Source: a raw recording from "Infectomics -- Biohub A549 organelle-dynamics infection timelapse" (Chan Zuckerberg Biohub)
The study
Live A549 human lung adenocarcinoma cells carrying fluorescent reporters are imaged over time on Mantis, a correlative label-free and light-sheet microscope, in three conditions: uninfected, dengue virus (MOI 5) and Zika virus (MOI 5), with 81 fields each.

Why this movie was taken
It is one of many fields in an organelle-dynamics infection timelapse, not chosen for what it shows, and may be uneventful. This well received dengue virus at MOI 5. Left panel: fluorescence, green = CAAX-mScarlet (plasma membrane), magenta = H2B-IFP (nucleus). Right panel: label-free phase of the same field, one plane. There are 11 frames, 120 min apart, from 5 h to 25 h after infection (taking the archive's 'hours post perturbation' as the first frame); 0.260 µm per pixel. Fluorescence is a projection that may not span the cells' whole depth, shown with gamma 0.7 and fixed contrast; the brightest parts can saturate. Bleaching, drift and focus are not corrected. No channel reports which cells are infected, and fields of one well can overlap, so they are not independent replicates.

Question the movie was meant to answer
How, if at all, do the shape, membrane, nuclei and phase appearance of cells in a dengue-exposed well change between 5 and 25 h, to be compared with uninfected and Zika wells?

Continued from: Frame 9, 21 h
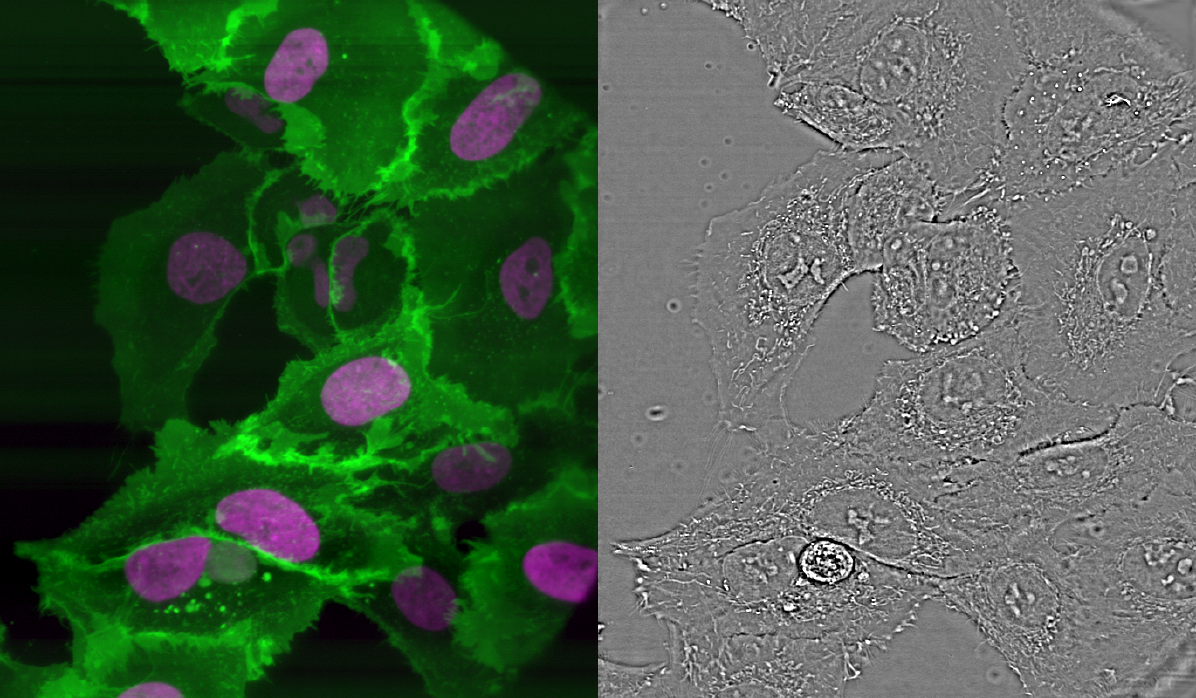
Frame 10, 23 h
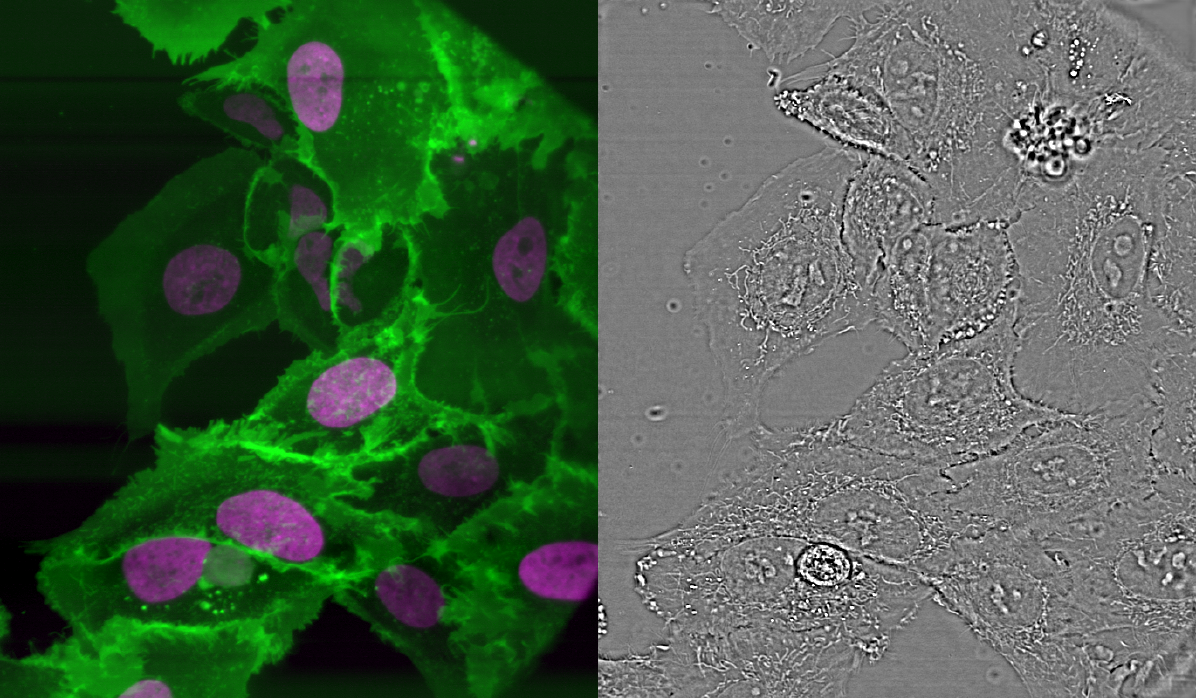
The large upper cell has very probably died by apoptosis. At 21 h its nucleus was large and smooth, with only scattered refractile granules in its cytoplasm; now that nucleus is gone, and its territory holds a tight cluster of refractile blebs with only a few tiny, bright H2B fragments. In apoptosis, caspases drive chromatin fragmentation and actomyosin blebbing, which can finish within two hours. Most of its chromatin may have been lost or may lie outside the projected depth. Migration out of the field, with another cell dying there, is less likely. Dengue could contribute at this stage, but one death proves nothing without the uninfected wells.

The topmost cell has advanced over the gap to the lower pair, replacing the strands there with a broad sheet. New CAAX-mScarlet vesicles dot it, possibly endosomes taking up membrane or debris from its dead neighbour. In the pair, the two-piece nucleus is now one tapered body while its sister's is pinched into two pieces, favouring lobing or overlap over fragmentation.

The older corpse's granular vacuole persists, with still fainter H2B.

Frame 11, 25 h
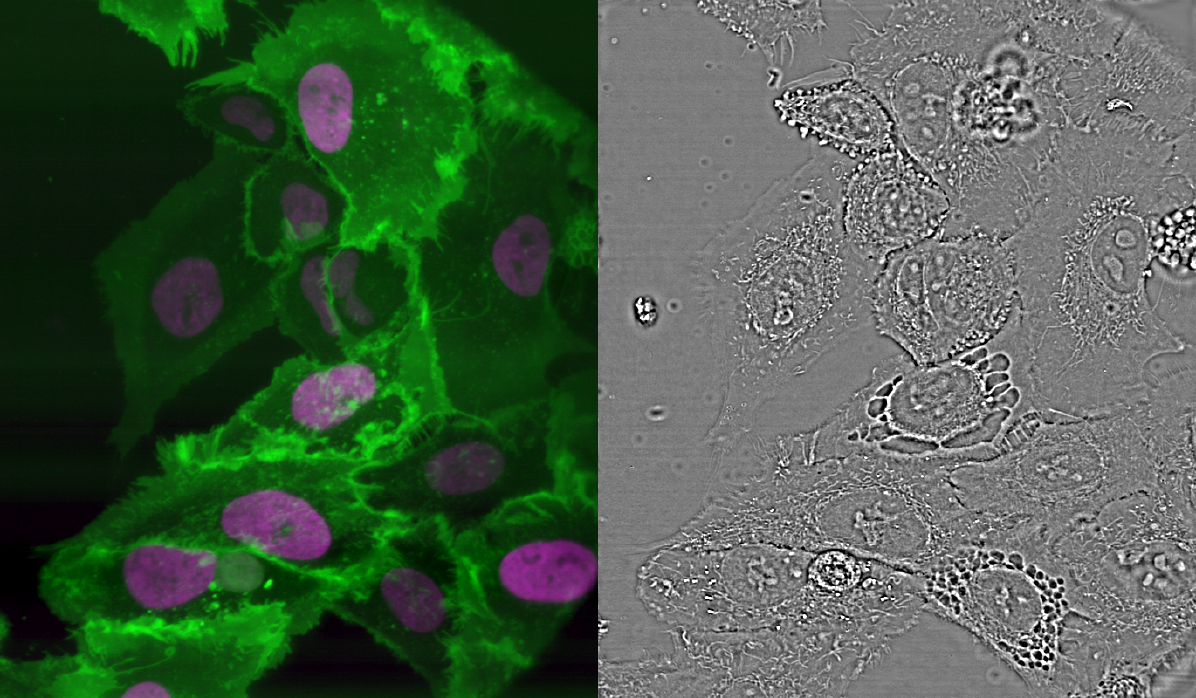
Two cells have become strongly vacuolated within two hours, the sharpest change so far that could reflect stress. The polygonal cell now has large, clear compartments around its nucleus, some elongated to about 14 µm, and the cell just beyond the central cell's lower contact is packed with rounder ones, mostly 1.5 to 3.5 µm. Both nuclei remain intact, so this is not overt death. CAAX-mScarlet outlines dark spaces in the polygonal cell, consistent with swollen endosomes or macropinosomes, although gaps opening along a contracting edge could explain its outermost spaces. The rounder vacuoles show no clear CAAX-mScarlet rims, so the two cells may not share one origin. Swollen ER is also possible: in other work, Zika virus causes ER-derived vacuoles (PMC6971992). Dengue replication vesicles are far too small to be these, and imaging or osmotic stress could contribute, so the control wells matter.

The apoptotic cluster has probably lifted onto the topmost cell, where it is out of focus and its H2B fragments are no longer visible. A second blebbed body at the field's edge, its blebs outlined by CAAX-mScarlet, may be another corpse. In the pair, the nucleus pinched at 23 h is still two-lobed and its sister's remains tapered, consistent with lobing or overlap. The engulfed corpse persists.

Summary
A549 cells crawl by extending protrusions, anchoring them and pulling in their rear, and they build contacts where their margins meet. From small islands at 5 h, covering about half the field, these cells migrated and spread until most were joined by 21 h and about four-fifths was covered. Retraction fibres, ruffles and smooth, probably tensed edges marked the remodelling. One dim cell probably divided between 7 and 9 h. Another rounded at 9 h and very probably divided by 11 h, and its daughters flattened by 13–15 h. A rounder cell, outlined by membrane at 5 h and tightly ringed from 7 h, sat against a neighbour whose nucleus bent around it from 9 h. It shrank at 13 h and lay inside that neighbour by 15 h. Its condensed chromatin then faded, probably through digestion, while the granular vacuole shrank only slightly and persisted to 25 h beside an intact host nucleus. By 23 h the large upper cell had very probably died by apoptosis, leaving refractile blebs and H2B fragments. By 25 h two cells had filled with large, clear vacuoles, though their nuclei stayed intact.

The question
The movie answers partly: it shows how these cells changed, but not whether dengue caused it. Cells became broader and more connected (5, 11, 15 and 21 h), while most nuclei stayed smooth and intact. Two uninfected fields and one Zika field also closed their gaps, so spreading is not a dengue effect. Membrane changes mainly followed migration and contact. Phase appearance changed most around the engulfed corpse (15–25 h), the apoptotic cell (23 h) and the vacuolated cells (25 h). There was no uniform cytopathic change, and division and motility continued. Vacuolation is the best candidate for a viral effect: another field of this well shows it at 23–25 h, but the control and Zika fields did not. Death is weaker evidence, since the uninfected fields also held rounded or dying cells and the Zika field had blebbing deaths. So few fields cannot establish frequencies, and infection status is unknown.

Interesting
1. Vacuolation arose within two hours in two separated cells and spared those between them. It could reflect swollen endosomes, macropinosomes or ER, or cell-specific stress, and a condition peculiar to this well is not excluded. I am confident of the vacuoles, but not of their origin. Dextran uptake, LAMP1 and ER markers, viral antigen staining and many matched control fields would test this.

2. The ringed cell had a single intact nucleus from 7 to 11 h, while its host's nucleus was already crescent-shaped from 9 h, as in entosis elsewhere (PMC5624876). Its chromatin condensed only afterwards, so it was probably enclosed alive. Engulfment is very probable by 15 h; active entry is only possible. Volumetric imaging every few minutes, a caspase reporter, ROCK inhibition and an acidity sensor could separate entosis from corpse uptake.

3. The dim upper-island cells had lobed or multi-part nuclei: one daughter at 13 h, one of the lower pair at 21 h and its sister at 23–25 h. That daughter's nucleus was smooth and single by 25 h, and the 21 h one became a single tapered body, which favours reversible deformation or overlap, though chromosome missegregation remains possible. Lobed nuclei also occur in the uninfected fields, so this need not be viral. Confidence is low. Lamin and DNA staining in confocal stacks, chromosome counting and lineage tracking would help.

